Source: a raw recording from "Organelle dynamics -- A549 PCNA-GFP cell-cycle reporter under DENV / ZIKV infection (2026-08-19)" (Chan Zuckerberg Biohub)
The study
Live A549 human lung adenocarcinoma cells, endogenously tagged with PCNA-GFP, were left uninfected (well B2) or infected with Dengue (B3) or Zika virus (B4) at MOI 5, with 25 fields filmed per condition. Seeding was 70,000 cells per well. Imaging was in 3D on the mantis correlative label-free and light-sheet microscope.

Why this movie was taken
It is one Zika field from a collection pairing a cell-cycle reporter with label-free imaging during infection. It was not chosen for what it shows and may be uneventful. Left: fluorescence, white = PCNA, which marks DNA replication foci in S phase. Right: label-free phase of the same field, one plane. No channel reports which cells are infected. 67 frames, 30 min apart, 5 h to 38 h after infection; virus was added before filming. 0.227 µm per pixel. Fluorescence is a projection that may not span the full cell depth, reduced in size, at gamma 0.55 and fixed contrast; the brightest parts can saturate. Bleaching, drift and focus are uncorrected. Fields of one well can overlap, so they are not independent replicates.

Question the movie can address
Do the PCNA signal, cell division, and the shape and number of cells change over this period in a Zika-exposed well, and if so, when and in which cells?

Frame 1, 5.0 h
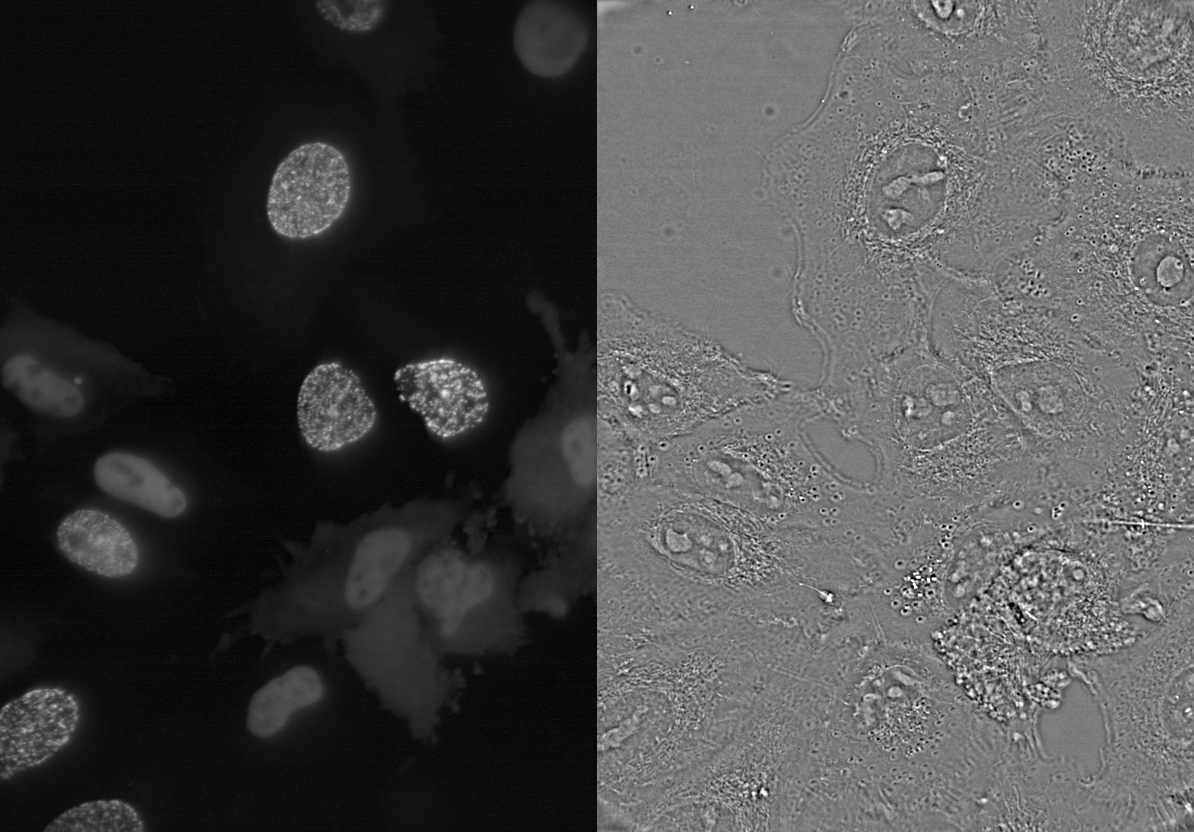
These A549 cells are lung epithelial cancer cells that divide asynchronously, and their endogenous PCNA-GFP reports where each one is in the cell cycle. PCNA is the ring-shaped clamp that holds DNA polymerases on the template. It spreads through the nucleoplasm in G1 and G2 and gathers at active replication sites in S phase. Zika virus copies its RNA on ER membranes in the cytoplasm and does not need this machinery, but in other cell types infection can disturb S phase, division and survival. The movie can test whether that happens here, although nothing marks which cells are infected.

At 5 h the population is still replicating DNA: about half of the visible nuclei carry PCNA foci and the rest are diffuse. Of the two neighbouring S-phase nuclei, one has fine, scattered foci, suggesting earlier S phase, while the other has coarser foci, many along its rim, as in mid S phase. PCNA is excluded from nucleoli, which phase shows as prominent bodies. Most cells are flat and spread beside an open gap. A few also hold PCNA in the cytoplasm, and a densely granular cell lies among them; it may be stressed, but this early that cannot be assigned to virus. No cell is clearly in mitosis.

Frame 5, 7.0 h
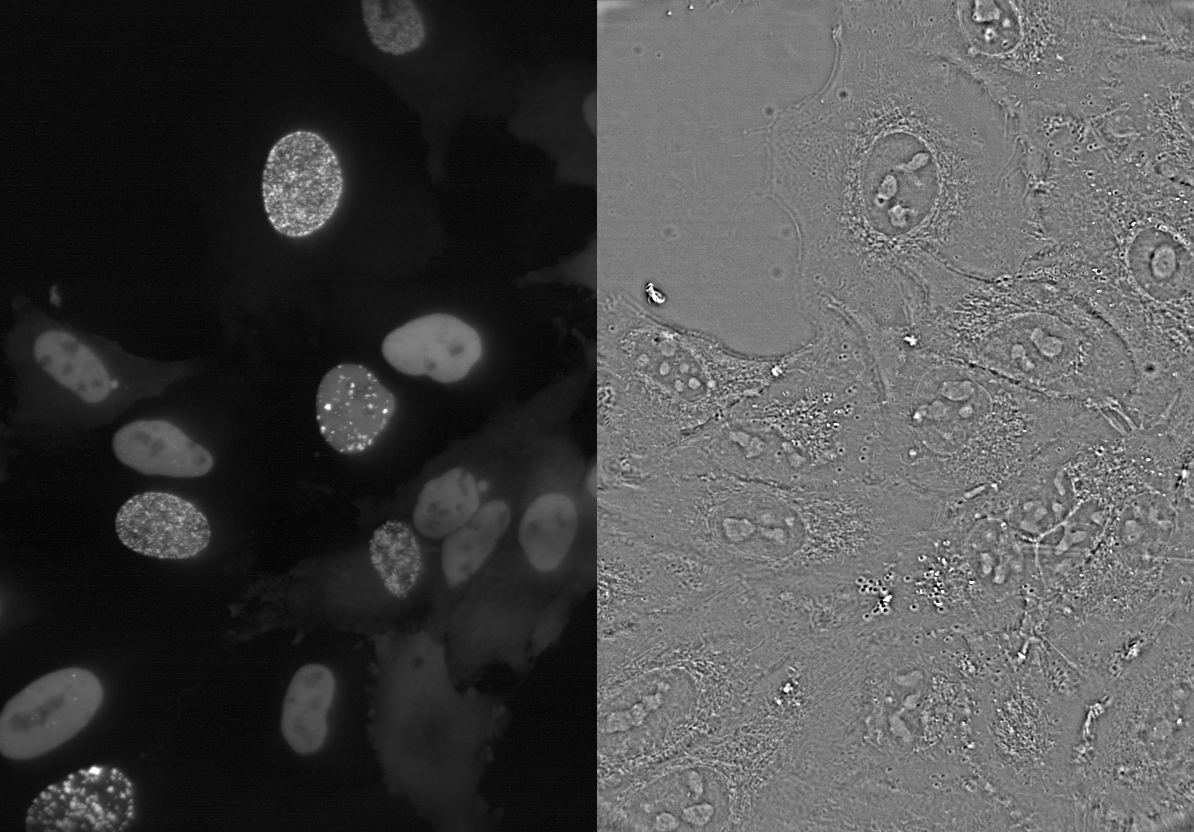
Replication is finishing on schedule in several cells, so virus exposure has not visibly halted S phase here. As the last, mostly heterochromatic DNA is copied, PCNA gathers into fewer, larger foci and then disperses. The coarser neighbour coarsens further by 5.5 h, keeps only a few foci at 6 h and is diffuse by 7 h, consistent with G2. Its finer-patterned partner follows about an hour later, with sparse bright foci left at 7 h, and a third nucleus also goes diffuse.

Entry into S phase continues too: in the cluster, a nucleus with cytoplasmic PCNA switches from diffuse to focal between 6 and 6.5 h, probably as clamps load at firing origins.

One cell rounds up at 5.5 h on retraction fibres, probably in mitosis; by 6 h a respread cell there has a dim nucleus and cytoplasmic PCNA, probably a daughter. The granular cell resolves into two adjacent nuclei and flattens, so it has probably just divided. Beside it, a PCNA-filled sheet with no visible nucleus spreads from the same granular mass, so that division may have put both nuclei on one side and left an anucleate fragment.

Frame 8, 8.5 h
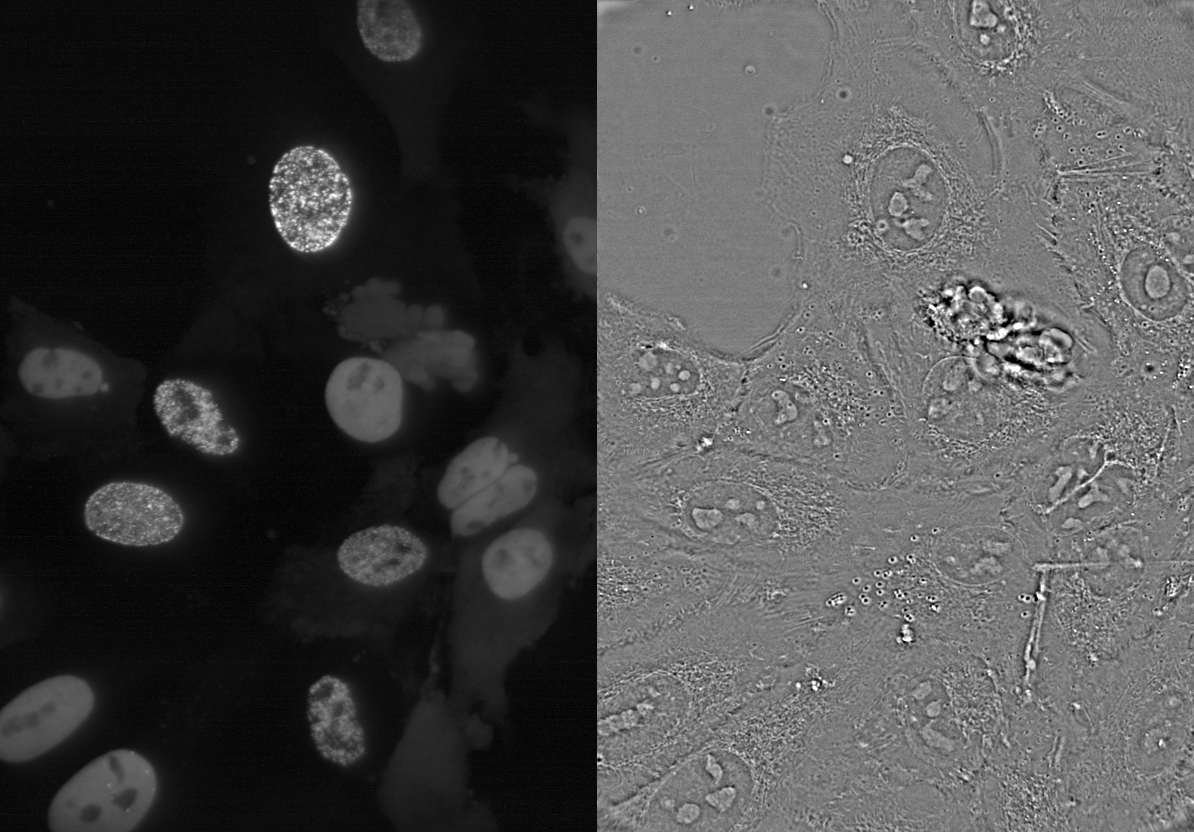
A cell has gone from finished DNA replication to division: the former coarse-focus neighbour, diffuse by 7 h, is still flat at 7.5 h. By 8 h it has rounded on retraction fibres, and PCNA fills the whole cell at a lower level with no nuclear boundary, as expected once the nuclear envelope breaks down. By 8.5 h it is two adjoining, heavily blebbing masses, most likely late cytokinesis, when cortical actomyosin contracts strongly. Blebbing also accompanies apoptosis, so reattached daughters with re-formed nuclei are needed to confirm it. Its G2 looks short, roughly 1–2 h.

Other cells change phase on their own schedules. The partner keeps only a few foci at 7.5 h and is essentially diffuse by 8.5 h; a nucleus with coarse late-S foci also disperses almost all of them by 8 h. Meanwhile, two diffuse nuclei enter S phase, a notched one by 7.5 h and a bean-shaped one by 8 h. S-phase entry, exit and mitosis all continue in this exposed well, though which cells are infected remains unknown.

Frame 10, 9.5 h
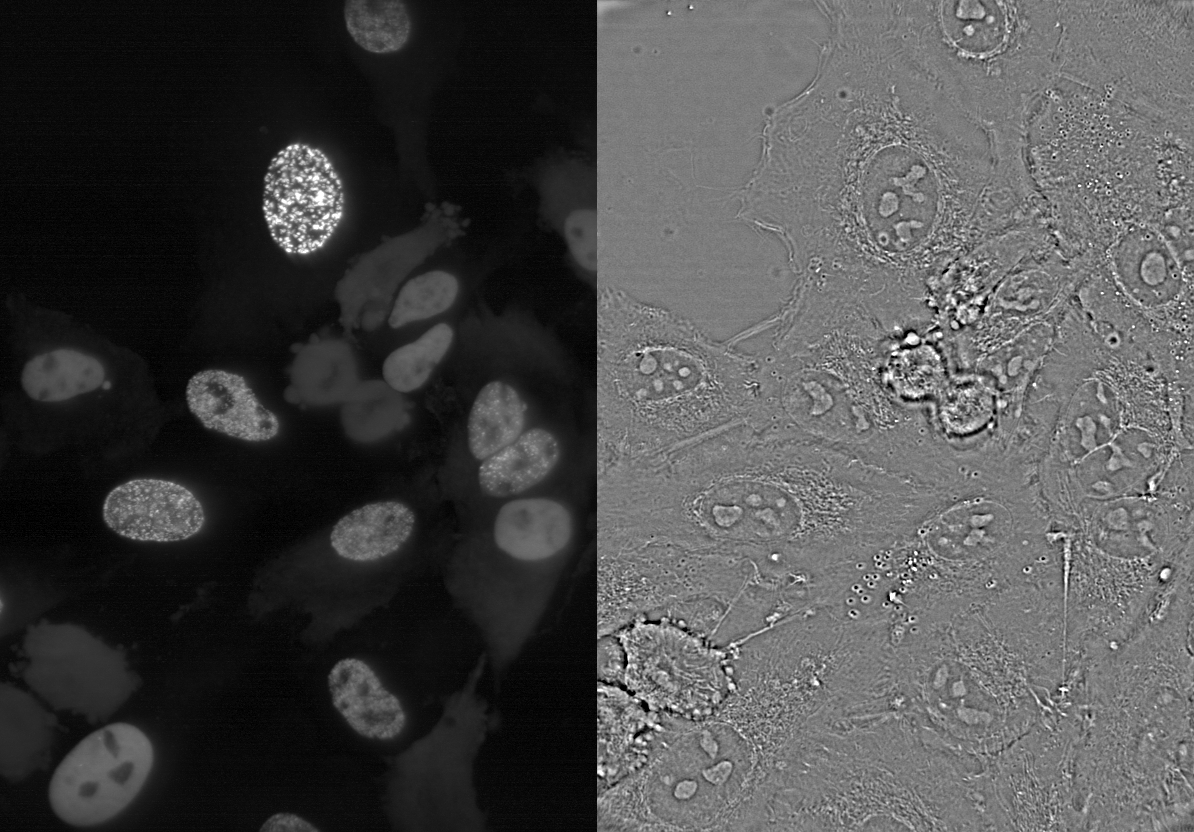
Two more cells enter mitosis and divide within an hour, so these cells show no sign of mitotic arrest. The former finer-patterned partner and an elongated cell at the field's edge both have diffuse nuclear PCNA at 8.5 h. By 9 h the PCNA fills each whole cell, indicating nuclear envelope breakdown, and by 9.5 h each has become two adjoining, blebbing bodies, consistent with cytokinesis. The partner had only just lost its last foci, so its G2 also looks short.

The earlier blebbing cell now favours division over apoptosis: two PCNA-rich nuclei form by 9 h and separate by 9.5 h, as expected when rebuilt envelopes re-import PCNA. Both nuclei, however, lie to one side of a dim, blebbing body without a clear nucleus, so unequal cytokinesis is possible.

The two adjacent nuclei that emerged from the granular cell at 5–5.5 h gain foci together by 9.5 h, about 4 h later, as expected of sisters or of two nuclei sharing one cytoplasm. In the brightest nucleus, foci coarsen as S phase advances.

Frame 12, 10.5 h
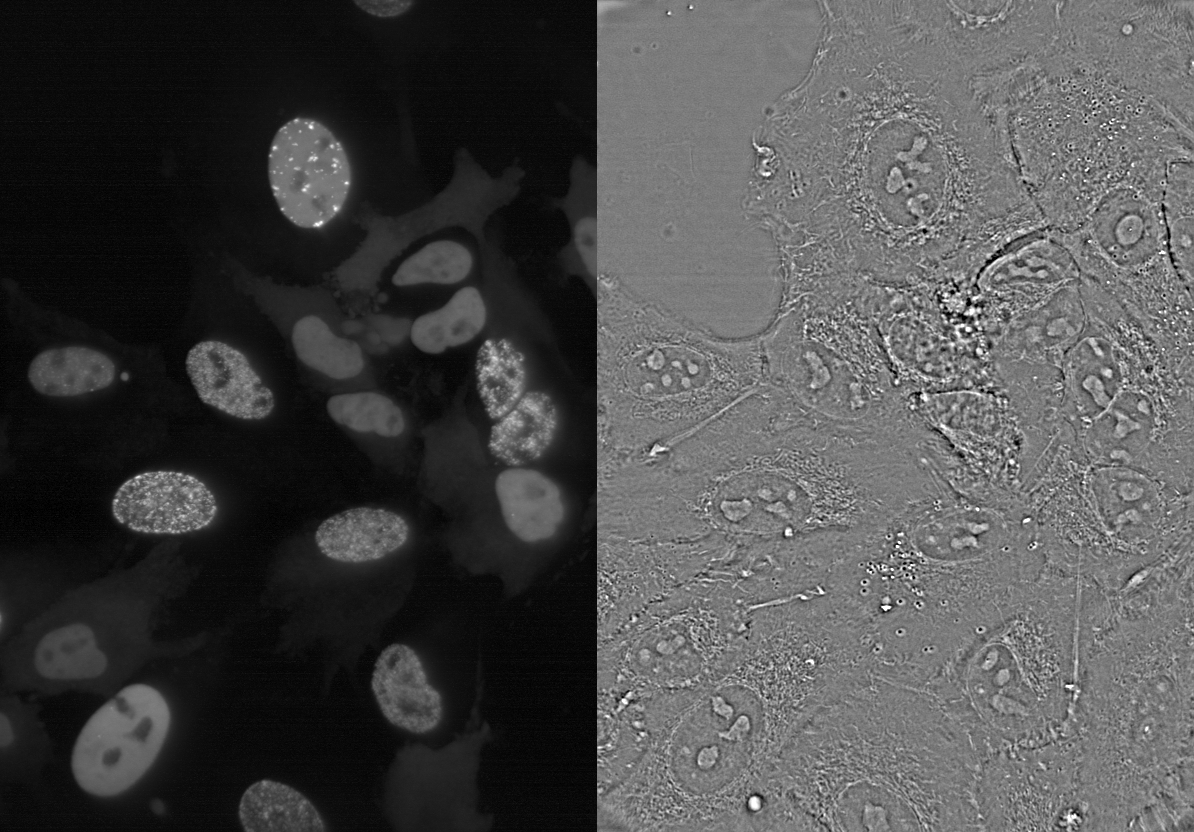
Both cells that were in cytokinesis are returning to interphase. The former finer-patterned partner's two daughters show nuclei inside PCNA-filled cytoplasm at 10 h. By 10.5 h the nuclei are smooth and larger, the cytoplasm is dimmer and the cells are flattening, consistent with rebuilt envelopes importing PCNA in early G1. At the field's edge, the visible daughter does the same.

The first divider now looks more abnormal: its dim body spreads into a flat, branched sheet, still with no visible nucleus, beside the two nuclei. An anucleate fragment left by unequal cytokinesis is the likeliest reading. Its spreading argues against apoptosis, though an out-of-plane nucleus remains possible. One such error cannot be attributed to Zika.

The brightest nucleus nears the end of S phase: its dense, coarse foci at 10 h become a few bright spots by 10.5 h, with smooth PCNA between them, as finished forks release clamps. The paired nuclei stay synchronized as their foci brighten into clumps, consistent with more origins firing in both early in S phase.

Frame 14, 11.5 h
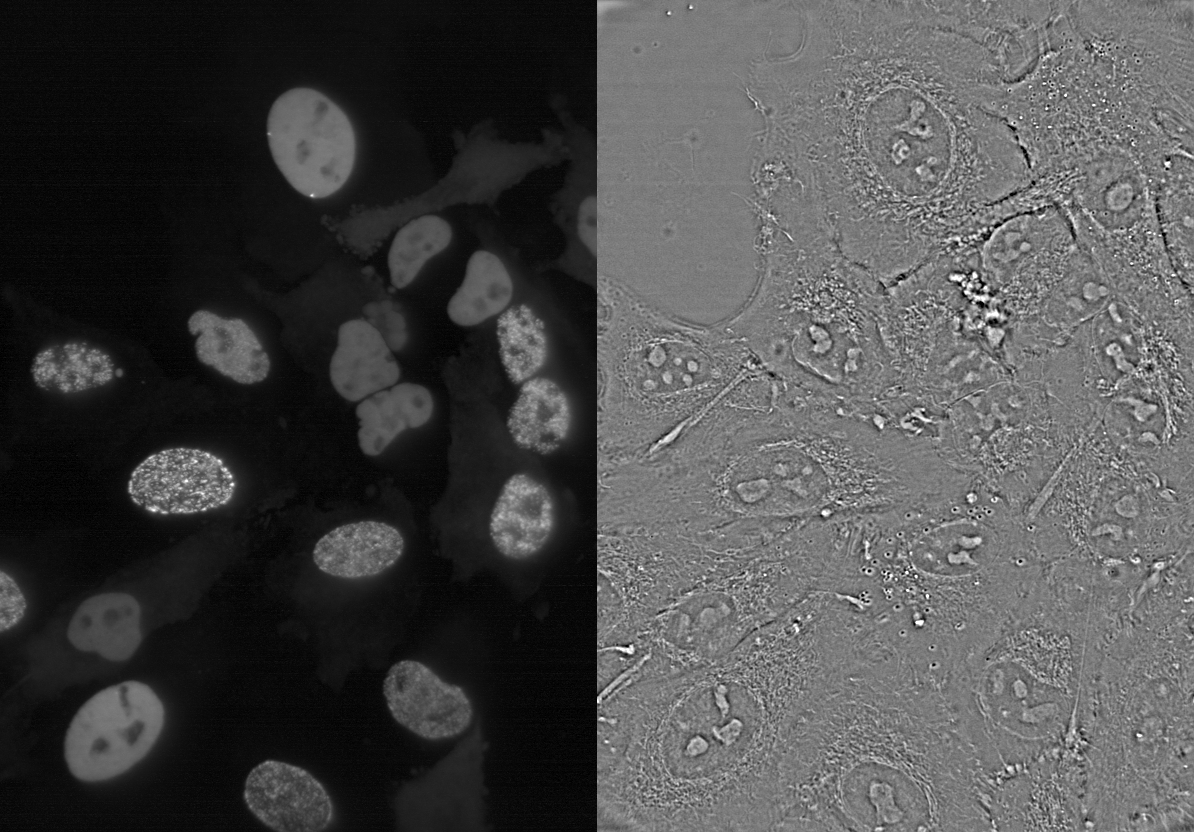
Three S-phase stages advance at once, so replication is still starting, progressing and finishing in this exposed well. The brightest nucleus is nearly done: by 11 h only a few rim foci remain, as the last forks release their clamps, and by 11.5 h about two persist. Meanwhile, the nucleus below the synchronized pair goes from nearly diffuse to strongly focal within 30 min, and a left-hand nucleus also gains foci, consistent with many origins firing together. Both begin with clumped foci, like the pair, so in these cells clumping marks early S. The large oval nucleus gains brighter rim foci, as expected toward mid S.

The former partner's daughters flatten further, and their nuclei enlarge and press together; the lower one becomes lobed, perhaps from crowding or cytoskeletal tension. The first divider's sheet stays spread and shifts position without a visible nucleus, which strengthens the fragment reading.

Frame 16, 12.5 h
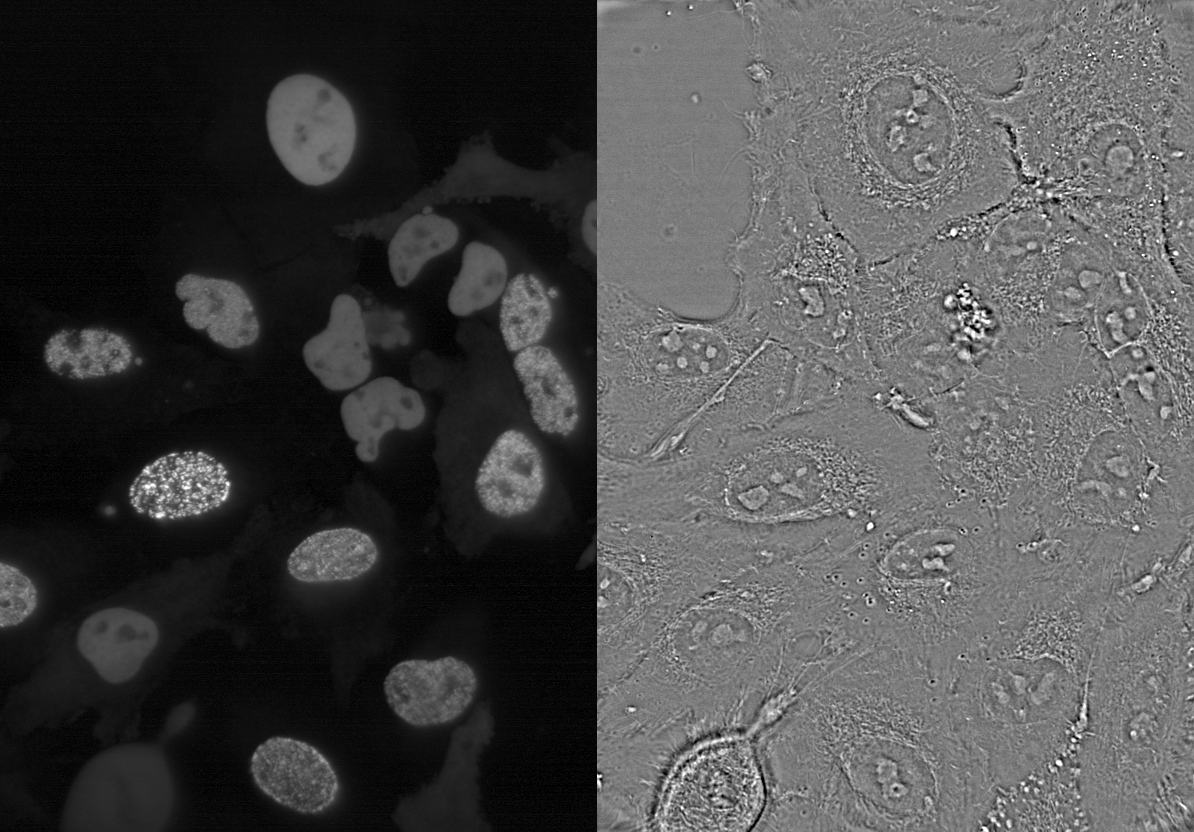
Another cell enters mitosis, and this time nuclear envelope breakdown is caught before rounding. The large diffuse nucleus at lower left is intact at 11.5 h. By 12 h its PCNA fills a still flat, angular cell and phase shows no clear nuclear outline. This comes about 4 h after it lost nearly all its foci, at 8 h, so its G2 is longer than those of the first dividers. The dimming fits dilution of the nuclear pool into the cytoplasm. By 12.5 h the cell has rounded up, leaving a thick process attached to the substrate. Cortical tension and loosening of adhesions probably drive that rounding. The cell has not divided yet, and 30 min in this state is no sign of arrest.

The brightest nucleus has lost its last two rim foci by 12 h, marking S-phase exit into G2. In the large oval nucleus the foci become coarser, brighter and better separated, as expected in mid to later S. The synchronized pair and the recent S-phase entrants remain focal.

The former partner's lower daughter nucleus develops a distinct protrusion. Crowding remains possible, but a segregation or envelope-reassembly defect could also shape it.

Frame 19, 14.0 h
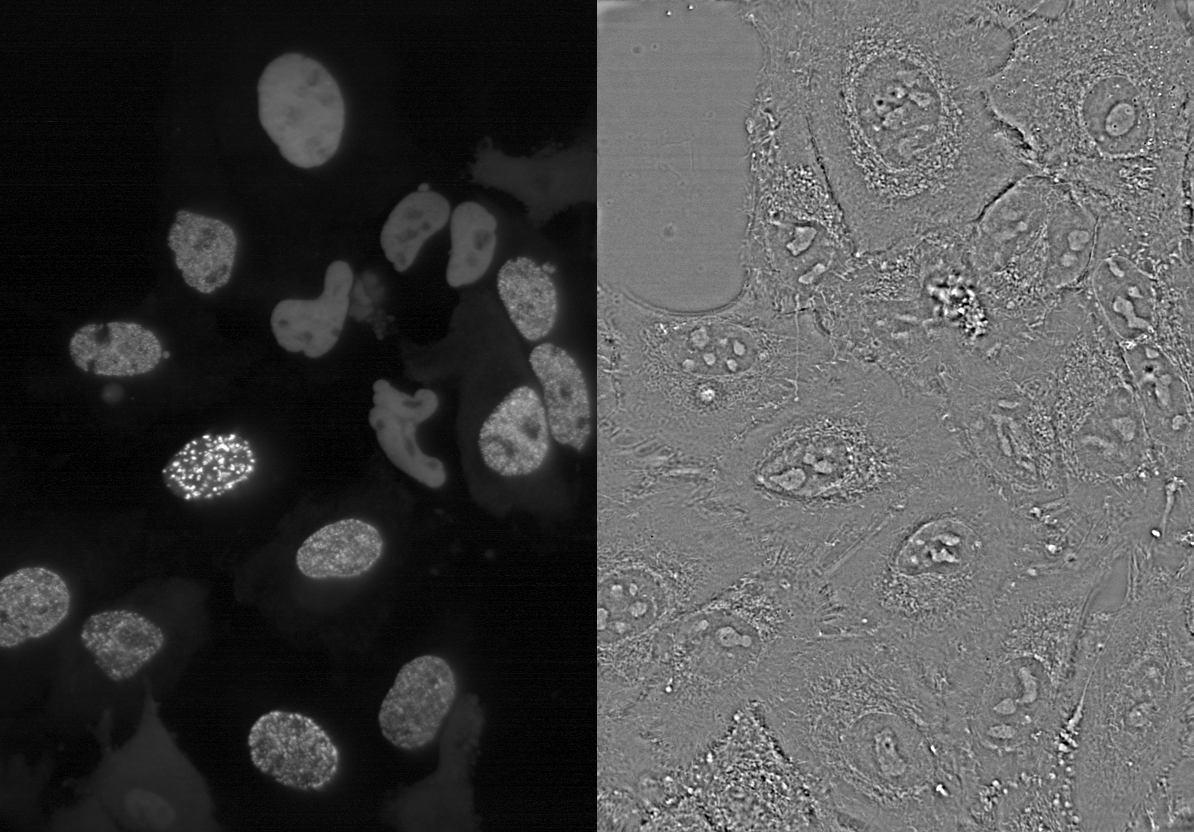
The cell that had just rounded completes division: by 13 h it is two adjoining bodies, about an hour after its envelope broke down, and by 13.5 h the visible daughters are flat and angular. At 14 h one shows a faint nucleus in PCNA-filled cytoplasm, consistent with early re-import. Mitosis still runs at normal speed here.

Replication also continues. The diffuse nucleus just above this pair, a daughter of the field-edge division at 9.5 h, turns grainy by 13.5 h and clearly focal by 14 h. It has entered S phase only about 4 h after it was born, a short G1. In the large oval nucleus, foci become fewer, larger and brighter, as expected in later S.

The former partner's daughters move apart, yet both nuclei bend further and the lower becomes long and branched. This weakens the crowding explanation; cytoskeletal forces on a soft or misassembled envelope are likelier.

The first divider's two nuclei now lie close together within what looks like one phase outline, favouring a binucleate cell, while the nucleus-free sheet withdraws its long process.

